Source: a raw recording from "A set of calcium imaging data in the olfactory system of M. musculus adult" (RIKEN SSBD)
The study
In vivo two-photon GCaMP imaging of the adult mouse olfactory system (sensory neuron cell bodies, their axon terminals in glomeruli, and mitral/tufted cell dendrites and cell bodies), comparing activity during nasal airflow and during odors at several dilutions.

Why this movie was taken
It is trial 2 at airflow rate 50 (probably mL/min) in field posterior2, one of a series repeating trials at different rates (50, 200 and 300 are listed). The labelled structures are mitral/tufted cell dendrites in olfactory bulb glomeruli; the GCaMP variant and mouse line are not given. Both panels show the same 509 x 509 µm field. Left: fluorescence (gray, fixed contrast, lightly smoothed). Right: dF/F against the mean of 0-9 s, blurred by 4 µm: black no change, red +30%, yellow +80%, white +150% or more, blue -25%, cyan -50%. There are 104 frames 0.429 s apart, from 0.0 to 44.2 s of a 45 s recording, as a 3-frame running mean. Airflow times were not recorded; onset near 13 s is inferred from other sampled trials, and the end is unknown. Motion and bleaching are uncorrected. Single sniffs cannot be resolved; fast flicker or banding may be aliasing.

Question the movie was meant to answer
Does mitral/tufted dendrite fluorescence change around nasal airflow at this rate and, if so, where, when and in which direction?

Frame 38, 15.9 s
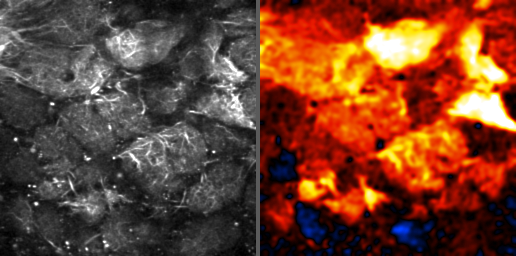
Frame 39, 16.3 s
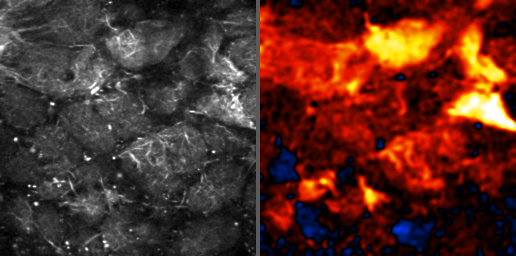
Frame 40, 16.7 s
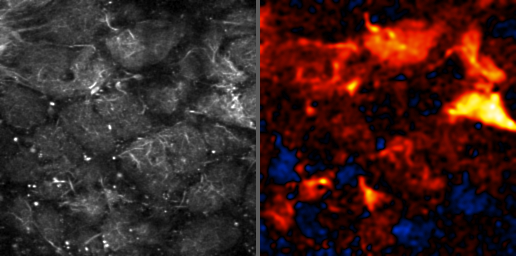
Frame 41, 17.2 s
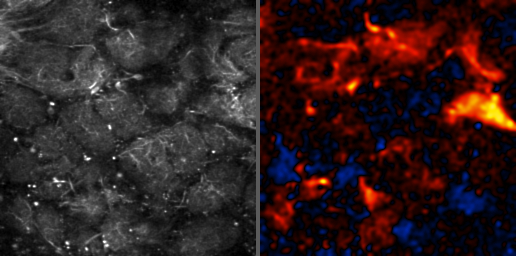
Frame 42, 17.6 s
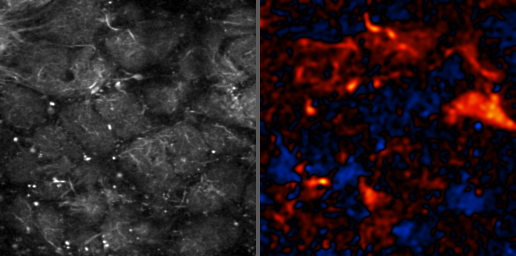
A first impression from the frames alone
At the lowest setting most tufts respond only transiently while airflow probably continues. Frames: a rise above 100% in several glomeruli largely clears between about 15 and 18 s. The notes report that at 200 and 300 in this field excitation lasts until about 23.5 s. Inference: weak flow may give an onset-only signal and stronger flow a sustained one. Sensory adaptation or presynaptic inhibition could set this, but so could a brief sniffing or arousal reaction to flow onset that ends by itself. That last option is not separated by trial-to-trial repetition, because it would also be stimulus-locked.

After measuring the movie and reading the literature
Weak nasal airflow excites most glomeruli only briefly
In one mouse olfactory bulb field, the gentlest airflow setting triggered an opening burst nearly as large as stronger settings did, but it died within about five seconds of onset, while a minority of areas signalled a second event about ten seconds after onset, when the stronger responses ended.

First, what is missing: no flow, valve or breathing trace comes with these files, so the cause of the transient cannot be tested here.

What is seen is firm within one field. At the 50 setting the field signal rises at 13.3 s, peaks at 14.6 s about 1.7 times above baseline and is gone by about 18 s. Across 145 strongly excited blocks, 141 were below a tenth of their peak by 18-23 s in all three rate-50 trials. In 125 of 145 this combined with a plateau in all three stronger trials, and 133 had a larger plateau at 300 than in either 200 trial. The right-edge glomerulus decays about a second later.

The opening burst changes little with rate, but it is not identical. As relative change it is 11% larger at 300, in 129 of 145 blocks; as raw fluorescence change it is 8% smaller, because resting brightness differed. Seventy-three nearly unclipped blocks give the same picture, so display clipping is not responsible; indicator saturation is not excluded. The three-frame average smears about 1.3 s and affects rise and decay times, but cannot turn a ten-second plateau into a transient.

Did flow simply stop early at 50? A minority of places argue against it. Near 23.5-25 s, 28 of 225 blocks rise in all three rate-50 trials, against none in ten control windows. The bottom-left glomerulus steps up most steeply at 23.6-24.0 s, and another stays suppressed until about 23.6 s in all six movies. That matches the end of excitation at 200 and 300. The caveat is that only three of those 28 blocks are strongly excited ones, so the transient glomeruli themselves barely mark the end. I infer a common command of about ten seconds; the air actually delivered is unknown.

Two causes remain nearly level: adaptation or inhibition in the nose and bulb, or a valve-opening puff alike at all settings. The second is favoured by similar slopes and a rate-50 decay about as fast as the stimulus-off decay in most sampled glomeruli, though not upper-left. Variable arousal is unlikely given the trial agreement, but a stereotyped sniff is not excluded.

The record holds no paper text. The likely source, Iwata and colleagues 2017, could not be read, and 'Fig1E' suggests it already displays this rate comparison. The nearest paper opened, PMC3027679, reports lower rat mitral/tufted firing at low deodorised flow; what remains is the similar onset with a missing plateau. Wu 2017 was unavailable. The observation is solid, but its biology is undecided.

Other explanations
1. Flow ended near 16 s at 50. For: abrupt fall; the bottom-left ramp from 17 s could be rebound; the later event is absent from most excited blocks (3 of 28 event blocks are strongly excited). Against: second rise in 28/225 blocks in 3/3 trials with none in control windows, suppression held to about 23.6 s. About 10%; flow could also have fallen while a valve still switched at the end.
2. Brief sniffing or arousal reaction. For: breathing not recorded; a stereotyped reflex would also repeat. Against: field peaks 1.66, 1.68, 1.68 with nearly superimposable traces, which argues against variable arousal. About 5%.
3. Display clipping makes peaks equal. Against: 73 nearly unclipped blocks show the same. Indicator saturation in strong glomeruli is not excluded, though weak blocks (0.67-0.82) also have a 300/50 peak ratio of 1.04. Neither explains the missing plateau.
4. Bleaching, drift, focus. Against: recovery to baseline, drift <=0.7 px, opposite signs in neighbours. Under 2%.
5. Odour residue in a stagnant line, a form of delivery transient; not testable here.

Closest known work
Nearest opened: PMC3027679 (passages opened), rat mitral/tufted units and LFP under simulated airflow. Same: deodorised airflow drives a subset of M/T cells (12/45), and firing is lower at low flow (24 vs 41 Hz). Differs: no glomerular calcium, higher flows (200-800 ml/min), mean rates. Left as new against it: a similar onset burst but no plateau at low rate.
PMC12506969 (passages opened): mouse GAD65 interneuron calcium under airflow; amplitude grows with flow and returns to baseline. Differs: interneurons, flow-dependent peak.
PMC13116878 (passages opened): basal glomerular map; cites airflow responses in ~50% of glomeruli for OSN axons and ~80% for M/T dendrites. No rate series in parts read.
PMC7335155 (passages opened): odours in constant 100 mL/min airflow; not a rate test.
PMC4585128 (abstract only): odour habituation from reduced peripheral input.
Tried, not available: PMC6596515 (Wu 2017, airflow patterns in bulb), PMC2227320, PMC4299258, PMC3159407. Wu 2017 is the most relevant unread.

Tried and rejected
- Aliased artificial sniffing behind the 0.27-0.28 Hz plateau wobble: phase shifts unevenly with image row and differs between trials; inconclusive. A first version crashed.
- Clipping as cause of equal peaks: rejected with nearly unclipped blocks.
- Trial-order habituation: 50_1, 50_2, 50_4 agree; 200_1 matches 200_4.
- Processing: the 3-frame mean smears about 1.3 s and sets part of the rise and decay times, but was applied equally and cannot turn a 10 s plateau into a transient. Undone gamma with unknown detector offset makes dF/F sizes approximate and peak ratios baseline-dependent. No z-projection or excerpting is described.
- Evidence against a rate-independent peak: 300 larger in 129/145 blocks as dF/F; I narrowed the claim to 'similar within about 10%'.
- Evidence against field-wide stimulus-end signalling: only 28/225 blocks. Sustained suppression across rates is rare: 25 blocks at 50, 4 in all six movies.

